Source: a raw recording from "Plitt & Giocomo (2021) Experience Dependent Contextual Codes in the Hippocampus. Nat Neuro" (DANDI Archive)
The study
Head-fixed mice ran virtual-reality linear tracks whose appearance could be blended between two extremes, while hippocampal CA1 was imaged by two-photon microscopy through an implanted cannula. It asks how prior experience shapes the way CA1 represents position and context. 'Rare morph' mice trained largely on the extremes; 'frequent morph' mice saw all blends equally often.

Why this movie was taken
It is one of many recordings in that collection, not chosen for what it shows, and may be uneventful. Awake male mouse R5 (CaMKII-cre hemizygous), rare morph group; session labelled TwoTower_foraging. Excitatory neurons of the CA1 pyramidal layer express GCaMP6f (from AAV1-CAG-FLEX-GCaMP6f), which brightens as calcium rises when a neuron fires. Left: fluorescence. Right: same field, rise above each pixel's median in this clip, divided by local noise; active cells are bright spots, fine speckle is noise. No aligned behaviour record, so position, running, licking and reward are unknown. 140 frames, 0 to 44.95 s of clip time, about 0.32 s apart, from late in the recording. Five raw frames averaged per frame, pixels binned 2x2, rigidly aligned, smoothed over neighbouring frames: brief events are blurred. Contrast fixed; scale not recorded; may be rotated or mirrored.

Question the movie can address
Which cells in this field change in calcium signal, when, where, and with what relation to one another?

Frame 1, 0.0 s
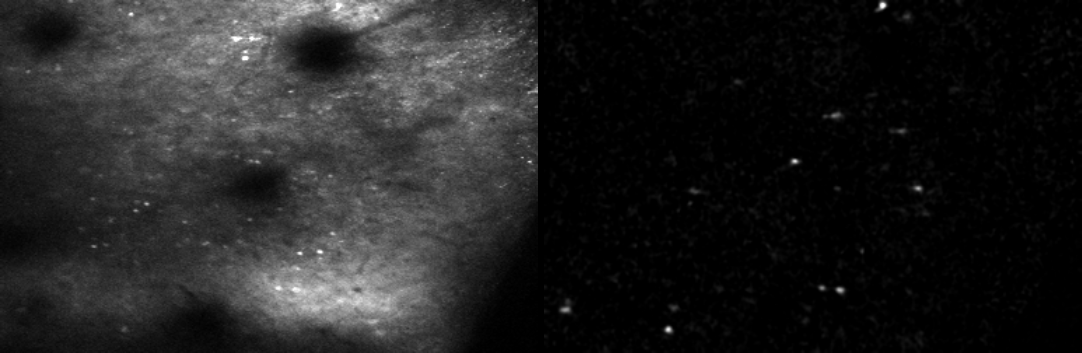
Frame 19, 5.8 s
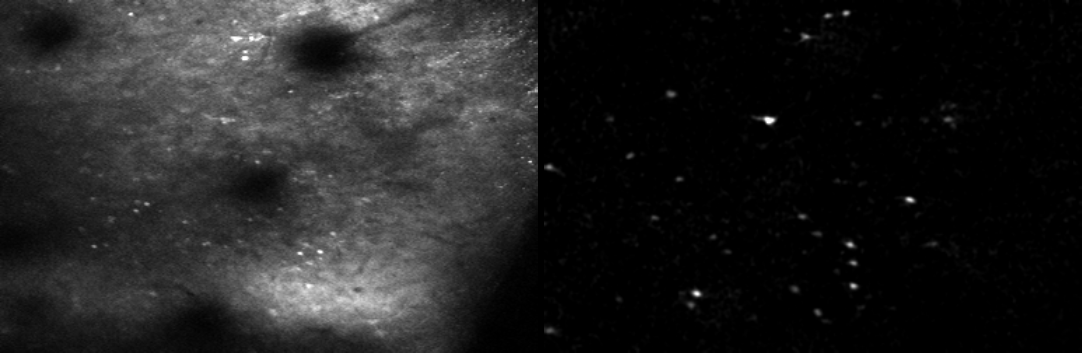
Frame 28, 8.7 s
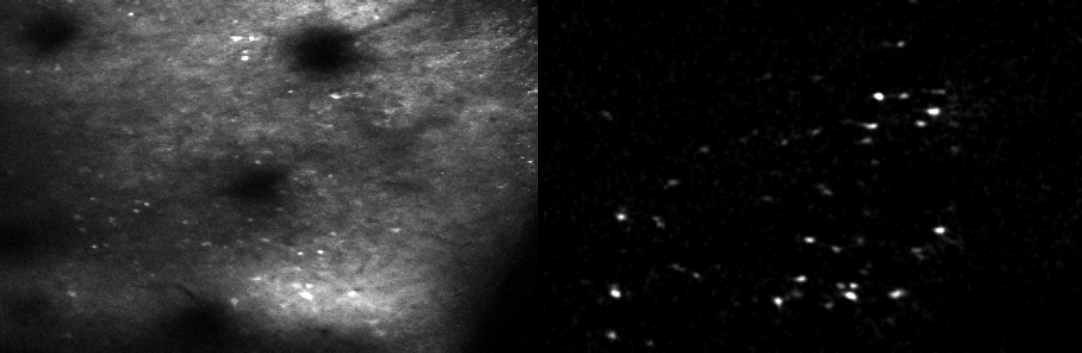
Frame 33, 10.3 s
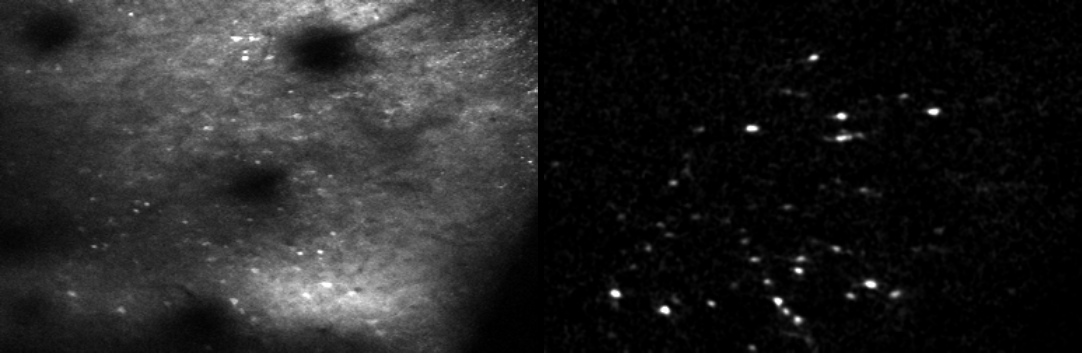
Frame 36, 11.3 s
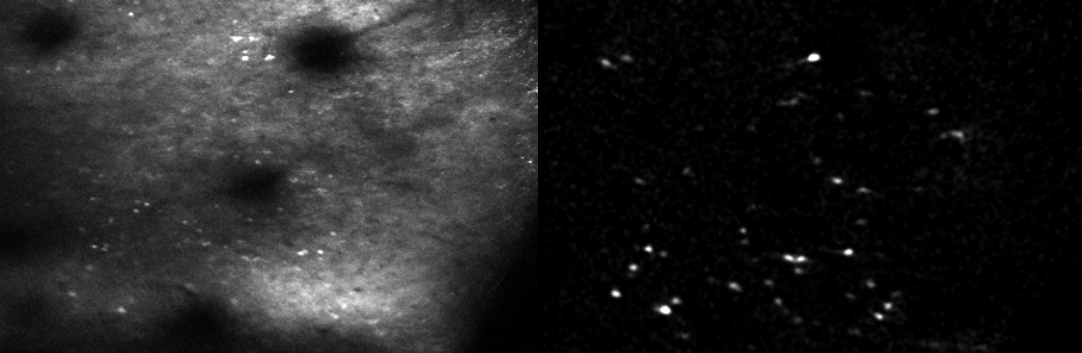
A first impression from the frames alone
An ordered set of CA1 cells comes on again after about 42 s. Seen: three sites active in the first 1.3 s are active again at 43.7 s in the same places. Two sites bright at 2.3 s are bright again at 45.0 s, so order and pace are both kept. A further lower right-of-centre site matches at 2.3 and 45.0 s, but a site at nearly the same place is also active at 35.9 to 37.2 s, so it is weaker evidence. Established: place cells on a second pass through the same track segment give behaviour-speed repeats, while replay runs much faster. Inference: place coding is the likeliest cause, but there is only one repeat and no position record.

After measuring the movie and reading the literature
Same brain cells fire again 42 seconds later
Eight hippocampal cell sites lit up in nearly the same order at the start and again 42 seconds later at the end of a clip, which most likely means the mouse passed the same stretch of its virtual track twice, although its position was not recorded.

What cannot be done comes first. This recording has no position record, so the test that would settle the cause, whether these cells fire at a fixed place over many laps, cannot be run. Borrowing position from the same mouse's other session failed: the match was below its shuffled null. The repeat is seen; its cause is inferred.

The first reader's observation holds. Eight of 429 cell sites fire in both the first and last three seconds, where fewer than two are expected. Each returns 42.0 to 42.7 s later, in nearly the same order (rho 0.88), and six of the eight are quiet in between. Most active sites, 23 of 31 early and 16 of 24 late, do not repeat. The population match (0.43) exceeds all 300 time-shift shuffles and all 500 shuffles of cell identity that keep synchrony. It survives dropping the clip's edge frames, and dropping the eight sites themselves, so weaker cells join in. It is less secure when neighbouring sites are thinned: 1 of 300 shuffles then reaches it. Drift, focus, bleaching and splicing do not explain it. Frame averaging blurs fast events but cannot join frames 42 s apart; excerpting leaves one repeat, cut at both ends.

The other movies show what such a repeat usually means. Four of five, including the same mouse's other session, show repeats above both nulls. In 10 of 11 long lap pairs the best-matching moments lie a median of 9 to 30 cm apart, against 69 to 127 cm by chance; the exception is mouse F2. So a second pass through the same part of the task is the best account, about 90%, and place on the track specifically about 65%.

Several measurements hold that second figure down. Periods between laps also repeat: 96 of 584 matching frame pairs over the controls, but 38 of 93 in this mouse. One matched window in that session kept order poorly, rho 0.07 to 0.28. In one mouse two lap pairs have near-zero same-position correlation. The silence before the second appearance does not mark a lap boundary; 26 of 28 such quiet frames in controls lie within laps. The 42 s gap, longer than the roughly 18 to 22 s between matching points in the other session, is unexplained; a slow lap or an intervening lap in another context would fit, but neither can be tested.

Lap-by-lap place firing is established (PMC8137926), as are between-lap population states (PMC11964937). The source paper could not be opened. No new biology remains: the observation is sound and ordinary.

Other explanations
1. Lap-boundary activity (time or distance since lap end, screen change, lap start) rather than on-track position: about 25%. For: between-lap periods repeat in control movies (best frame correlation 0.72, 0.72, 0.36, 0.35), and make up 38 of 93 matching pairs in the same mouse. Against: they are only 96 of 584 over all controls. The near silence at 42.0-42.4 s does not mark a boundary: the quietest frames in four control movies fall inside laps in 26 of 28 cases, many at low speed, and most lap starts are not quiet.
2. Cells tied to stopping or reward rather than place: within the 10% left outside lap-locked position or boundary, about 5%. For: quiet around stops. Against: no licking, reward or speed record here, so untested.
3. Awake replay: below 2%. The match lasts about 3 s at near-equal pace; replay is established to last around 0.1 s.
4. Chance: below 1%; 0 of 300 and 0 of 500 in the two nulls, though 1 of 300 with thinned sites.
5. Motion, focus, bleaching or splicing: below 2%.

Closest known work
Nearest opened: PMC8137926 (passages read), two-photon CA1 and CA3 place fields measured lap by lap on VR linear tracks. Same: CA1 cells firing at the same place lap after lap. Differs: position recorded, many laps. Nothing biological is left as new here.

PMC11964937 (passages read): CA1 population correlations on two VR tracks, with dark teleport activity closing a ring of states. Same: repeated population trajectory, including between laps, which covers rival 1. Differs: known position, learning over sessions.

PMC6363393 (not opened; abstract): seqNMF, unsupervised discovery of repeated sequences. Same: sequences found without behaviour. Differs: a general method.

PMC7906988 (not opened; abstract): place cells in head-fixed mice on a real floating track. Differs: not virtual reality.

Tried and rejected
Borrowing position from R5's other session: fields align at (43,-56) px and 109 active sites coincide against 67-84 at four wrong shifts, but the best cross-session population match without edge and plume sites (0.48) is below the shuffled 95th percentile (0.51). Bright spots in the first cross-session matrix were not the top match after that exclusion.

Reading the quiet at 42 s as a lap boundary: rejected, 26 of 28 comparably quiet control frames lie inside laps.

An intervening lap on the other morph as the reason for the 42 s gap: untestable, and mixed evidence. Laps of morph 0.25, 0 and 0.5 in other6 still match within 15-26 cm, while fragments of a morph 1 lap in other2 match morph 0 laps poorly.

A further repeat inside the clip: none above the null.

